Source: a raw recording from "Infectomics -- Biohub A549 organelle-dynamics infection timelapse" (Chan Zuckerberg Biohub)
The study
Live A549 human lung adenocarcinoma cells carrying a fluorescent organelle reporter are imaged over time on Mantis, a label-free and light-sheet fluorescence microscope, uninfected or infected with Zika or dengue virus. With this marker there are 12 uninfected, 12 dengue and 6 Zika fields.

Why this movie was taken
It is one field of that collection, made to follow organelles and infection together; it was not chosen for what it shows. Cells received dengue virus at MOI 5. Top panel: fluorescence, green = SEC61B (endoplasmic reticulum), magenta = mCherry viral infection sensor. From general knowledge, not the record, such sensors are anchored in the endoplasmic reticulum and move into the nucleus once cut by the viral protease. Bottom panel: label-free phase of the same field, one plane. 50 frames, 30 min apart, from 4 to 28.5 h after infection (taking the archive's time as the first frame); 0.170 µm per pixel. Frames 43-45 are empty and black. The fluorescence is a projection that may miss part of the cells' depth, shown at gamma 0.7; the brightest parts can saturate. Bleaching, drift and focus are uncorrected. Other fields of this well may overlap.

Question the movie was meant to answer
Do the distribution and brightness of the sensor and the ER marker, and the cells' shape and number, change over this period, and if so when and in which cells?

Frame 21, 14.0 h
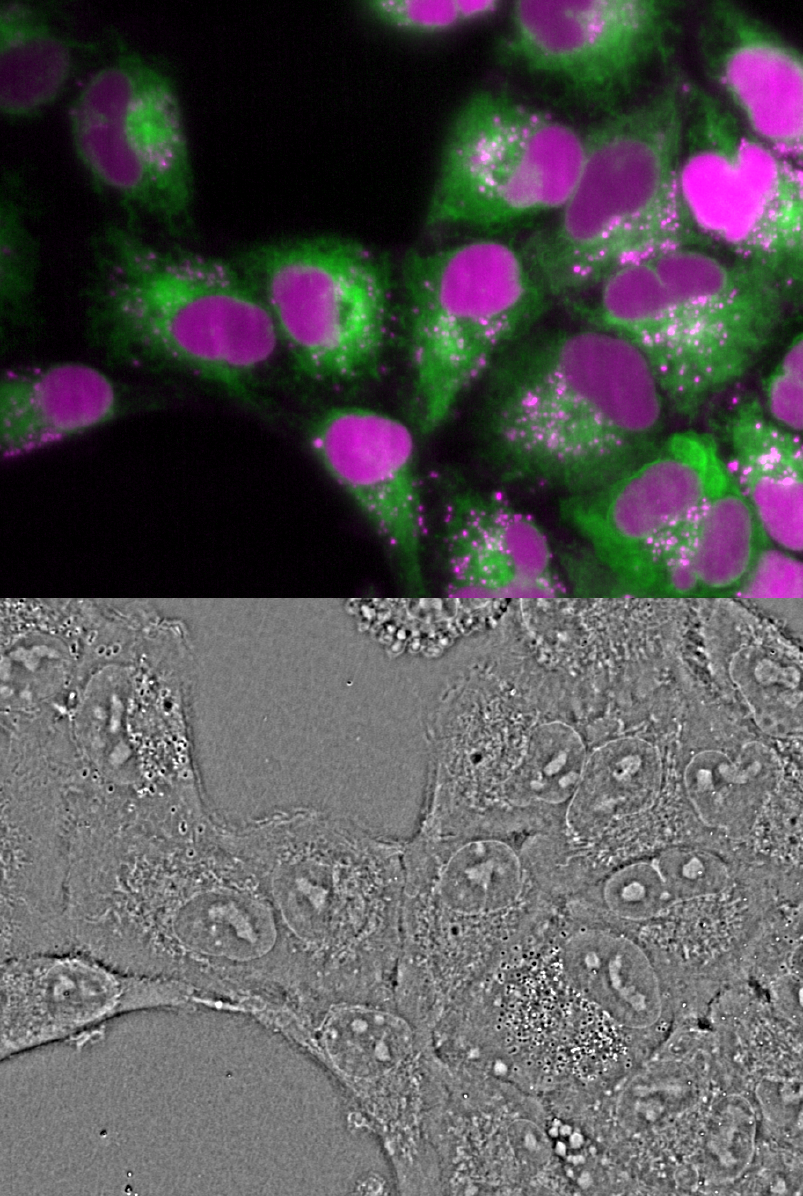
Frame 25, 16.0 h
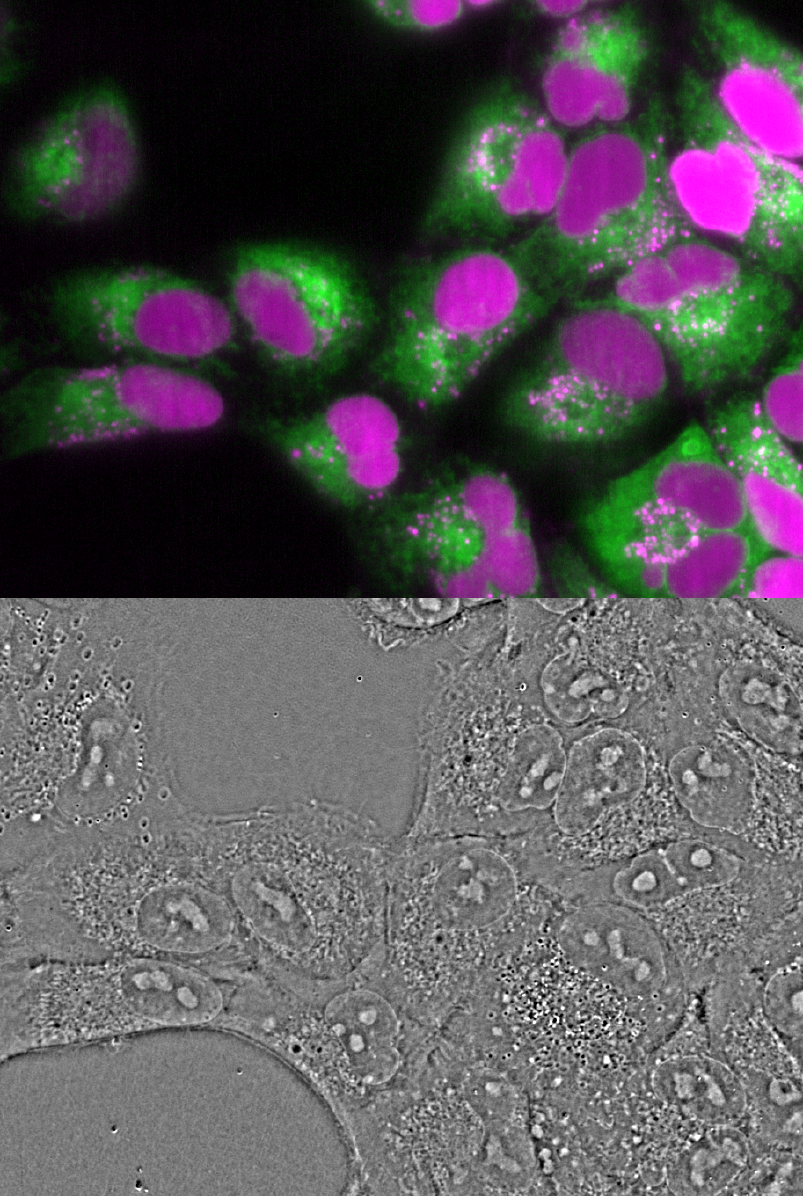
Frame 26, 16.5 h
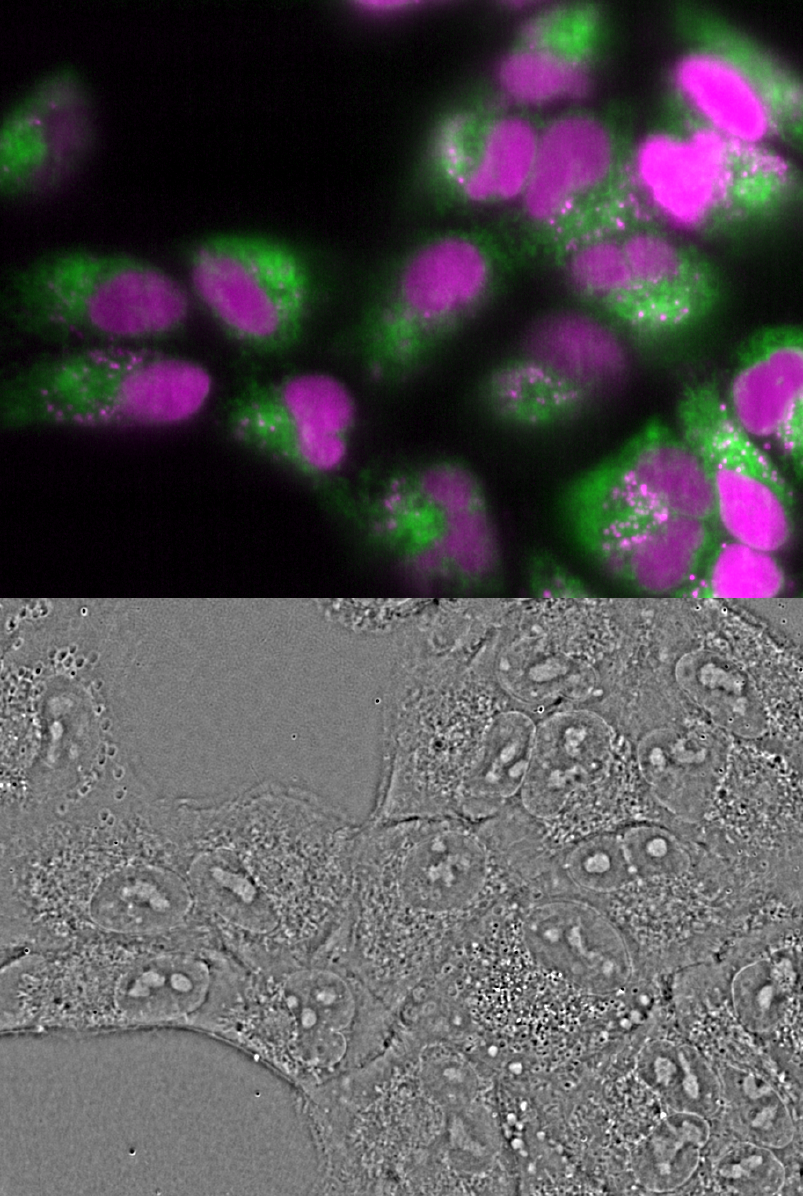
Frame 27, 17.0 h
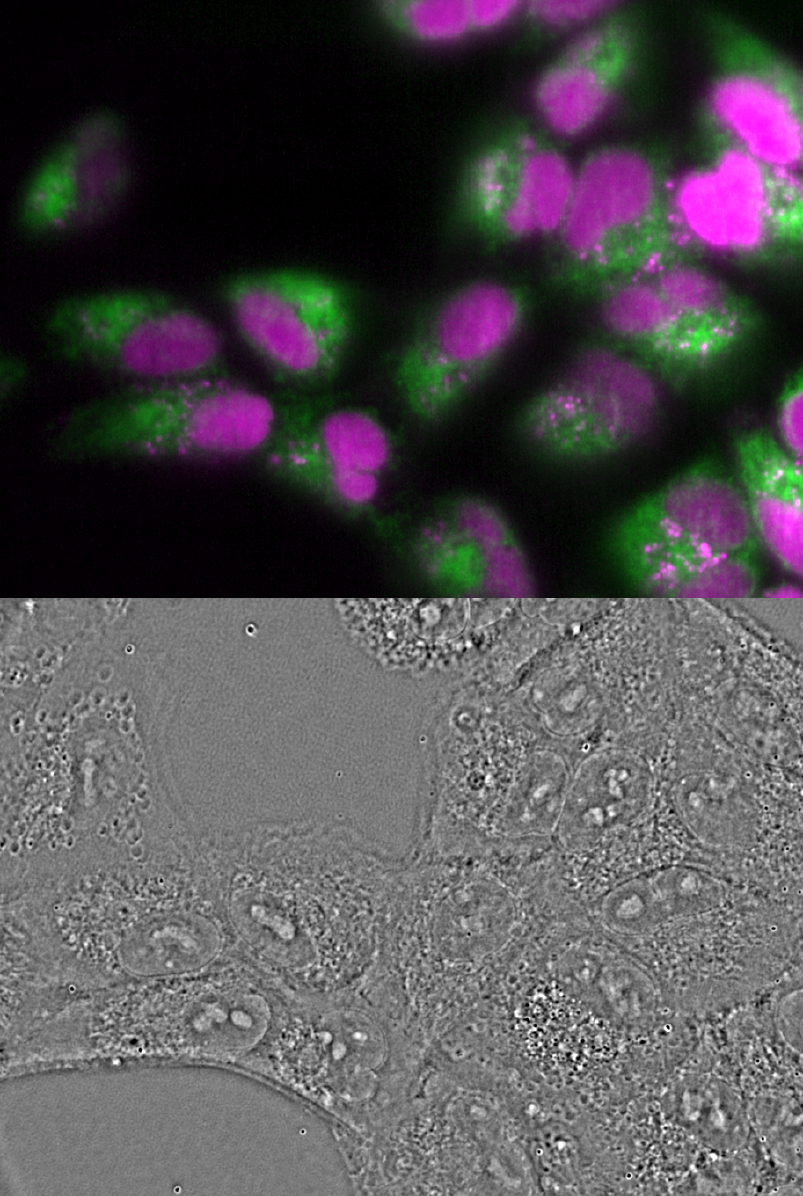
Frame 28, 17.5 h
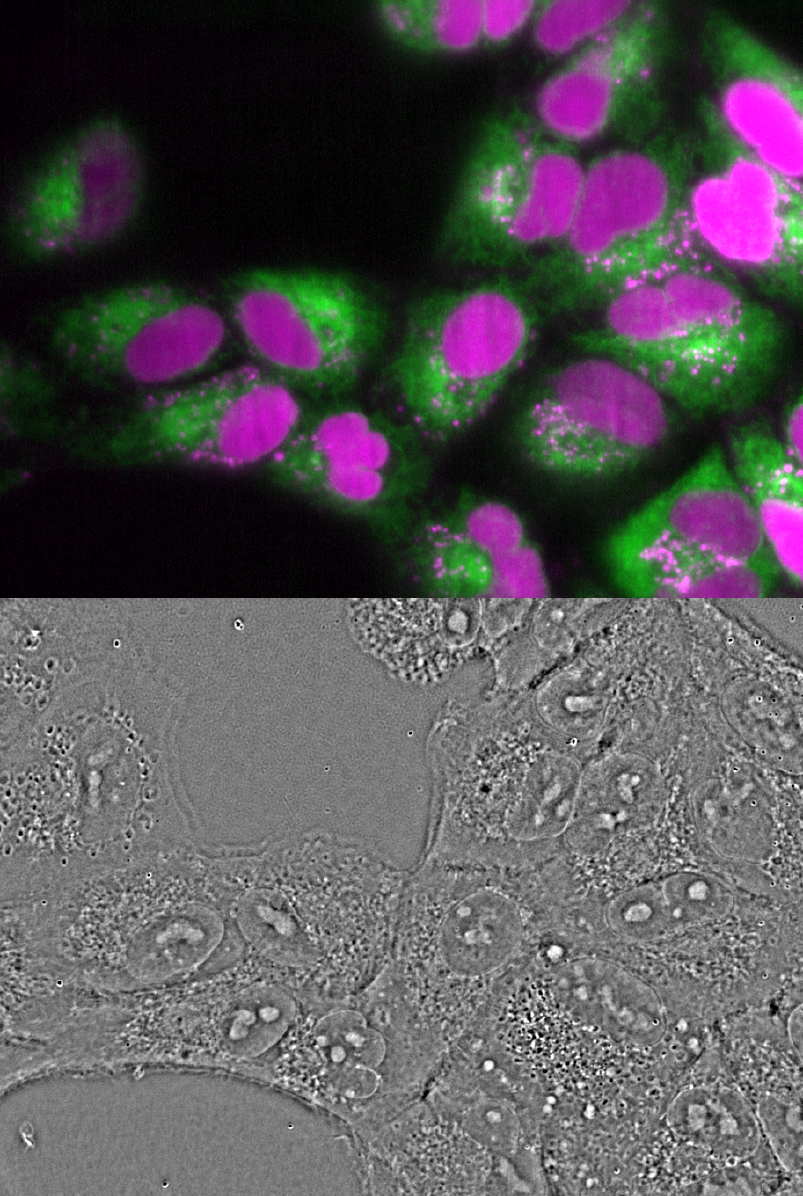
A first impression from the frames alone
SEC61B-rich juxtanuclear zones become encircled by sensor puncta in several cells after activation. Frames: puncta ring a SEC61B-rich centre in the binucleate cell and bottom cell at about 14 to 18.5 h; a bright SEC61B focus sits under the two-lobed nucleus from about 17.5 h to the end; the upper-left cell shows a ring. At 4 to 9 h puncta mostly intermix with the ER. Knowledge: flaviviruses gather ER into perinuclear replication compartments; lysosomes also surround the centrosome and Golgi normally. Inference: this arrangement could be a growing replication compartment excluding lysosomes.

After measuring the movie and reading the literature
Dengue gathers ER beside nucleus; puncta rings unproven
In two dengue-infected fields of one well, the endoplasmic reticulum collects into a bright patch beside the nucleus far more often than in three uninfected fields, as already known for dengue; the claim that sensor dots ring this patch failed in most of the cells named.

Tests that would decide the replication-compartment reading (dsRNA, NS3, lysosome, Golgi and centrosome stains) cannot be run on these movies. The ring test could be run and came out mostly against the claim.

Of four named cells, at most one has fewer puncta at a SEC61B-rich centre: the bottom cell (0.17 versus 0.30 per µm² at 4.5-6 µm, six central puncta), and weighting puncta by strength reverses even that. The two-lobed cell is flat and the upper-left cell has most puncta at its ER peak. The binucleate cell has the clearest ring, with a centre I placed by hand, but its centre is not distinctly ER-rich (ratio 1.05; 1.24-fold).

The ER patch is real. Three of four named cells develop a bright juxtanuclear SEC61B focus in the green channel alone. At 13-20 h, peaks at least 1.4 times surrounding ER were 54/92 and 59/117 in two dengue fields of one well, against 2/95, 3/100 and 8/44 in three uninfected fields; before 9 h the dengue fields had 6/69 and 2/64. These are repeated peak-frames, not cells. The sensorless dengue field shows a weaker rise, contaminated by dying cells.

Across peaks, puncta become less centred: 1.58 to 1.19 and 1.50 to 1.06 in the dengue fields. Against a virus effect, one uninfected field falls to 1.26, main's strength-weighted value (1.35) is above that field's (1.22), and C4_001001 returns to 1.32 later. Against exclusion by the focus, main's lowest late value is at weak foci (0.88) and not strong ones (1.09).

Could the data form produce this? Projection can stack a shell of puncta or thick cytoplasm into a ring or a bright patch; cell height was not measured. Gamma was inverted and green saturation was negligible. Blurred frames occur, but foci persist in sharp ones.

The best reading is dengue-associated ER gathering; cause and contents are inferred. This is known: live perinuclear main replication compartments (PMC10754076), toroidal viroplasms for Zika and dengue 2 (PMC8699624), resembling the island cell's torus, and perinuclear ER intensity rising with a nuclear reporter in live dengue infection (PMC9640912). The record has no paper and does not mention it. What remains new is a weak, unproven loosening of puncta in one well; occasional rings are best taken as normal pericentrosomal arrangement until stained and scored blind.

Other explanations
(1) Normal pericentrosomal arrangement of endolysosomes around centrosome/Golgi: poor for the ER focus (54/92 and 59/117 versus 2/95, 3/100, 8/44); the best account of the occasional rings, about 0.6 for these, since the clearest ring has no distinct SEC61B-rich centre. (2) Colour effect as cleaved sensor leaves the ER, so overlay looks greener: contributes to the overlay, but green alone shows the focus; <0.1 as sole cause. (3) ER stress, aggresome-like collapse or pre-death change: not separable without stains, about 0.15; two-lobed and upper-left cells persist to frame 50. B2's rise includes dying cells. (4) Thick cytoplasm beside the nucleus, summed in projection as infected cells round up: about 0.1; uninfected cells show it less, but cell height was not measured. (5) Focus drift: frames 26-27 and 36-39 are blurred, but foci occur in sharp frames (25, 29-33, 42, 46); <0.05. (6) Well/position effect: sensor-bearing dengue is one well, not excluded; B2 weakly argues against.

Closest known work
Nearest: PMC10754076 (opened, passages): flavivirus concentrates ER into perinuclear main replication compartments, followed live; ZIKV in HeLa, rising from 16 hpi, DENV reported likewise. Same: juxtanuclear ER concentration over a similar period. Differs: mostly ZIKV, RR-mNeonGreen, replication verified; passages returned did not discuss lysosomes. PMC8699624 (opened, passages): toroidal or spherical ER viroplasm beside a bean-shaped nucleus, centrosome at the core, Golgi and microtubules around, for ZIKV and DENV2. Differs: SNB19 cells, DENV mature at 48 h. PMC9640912 (opened, passages): nearly this assay; ER-anchored nuclear reporter with ER marker, live DENV in U2OS, translocation from about 8 h and perinuclear ER intensity rising with it; no puncta ring in the passages read. PMC13288479 (opened, passages): asymmetric ZIKV and WNV replication vesicles at the MTOC in A549. PMC3931630 (abstract only): mCherry released from a lysosomal fusion, a lead for lysosomal puncta. PMC7708840 (abstract only): ZIKV dense tubular matrix in the central ER. Left as new: at most a weak loss of central puncta concentration, unproven.

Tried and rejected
Unmasked puncta detection marked nuclear rims as puncta, so its puncta profiles are discarded and its eligibility filter for peak fractions is contaminated; masked fractions from a check are preferred. A check failed; a check returned no numbers. A check did not include B4_002001 or remove debris. A check used every second frame, pools repeated cells (intervals too narrow), and masking loses puncta near nuclei and in dim periphery, which could hide part of a ring. Puncta density is also measured around green maxima, not around ring centres, except in the binucleate cell, where I placed the centre by hand and so favoured finding a ring. No blind ring scoring, per-cell tracking or colocalisation test was done.

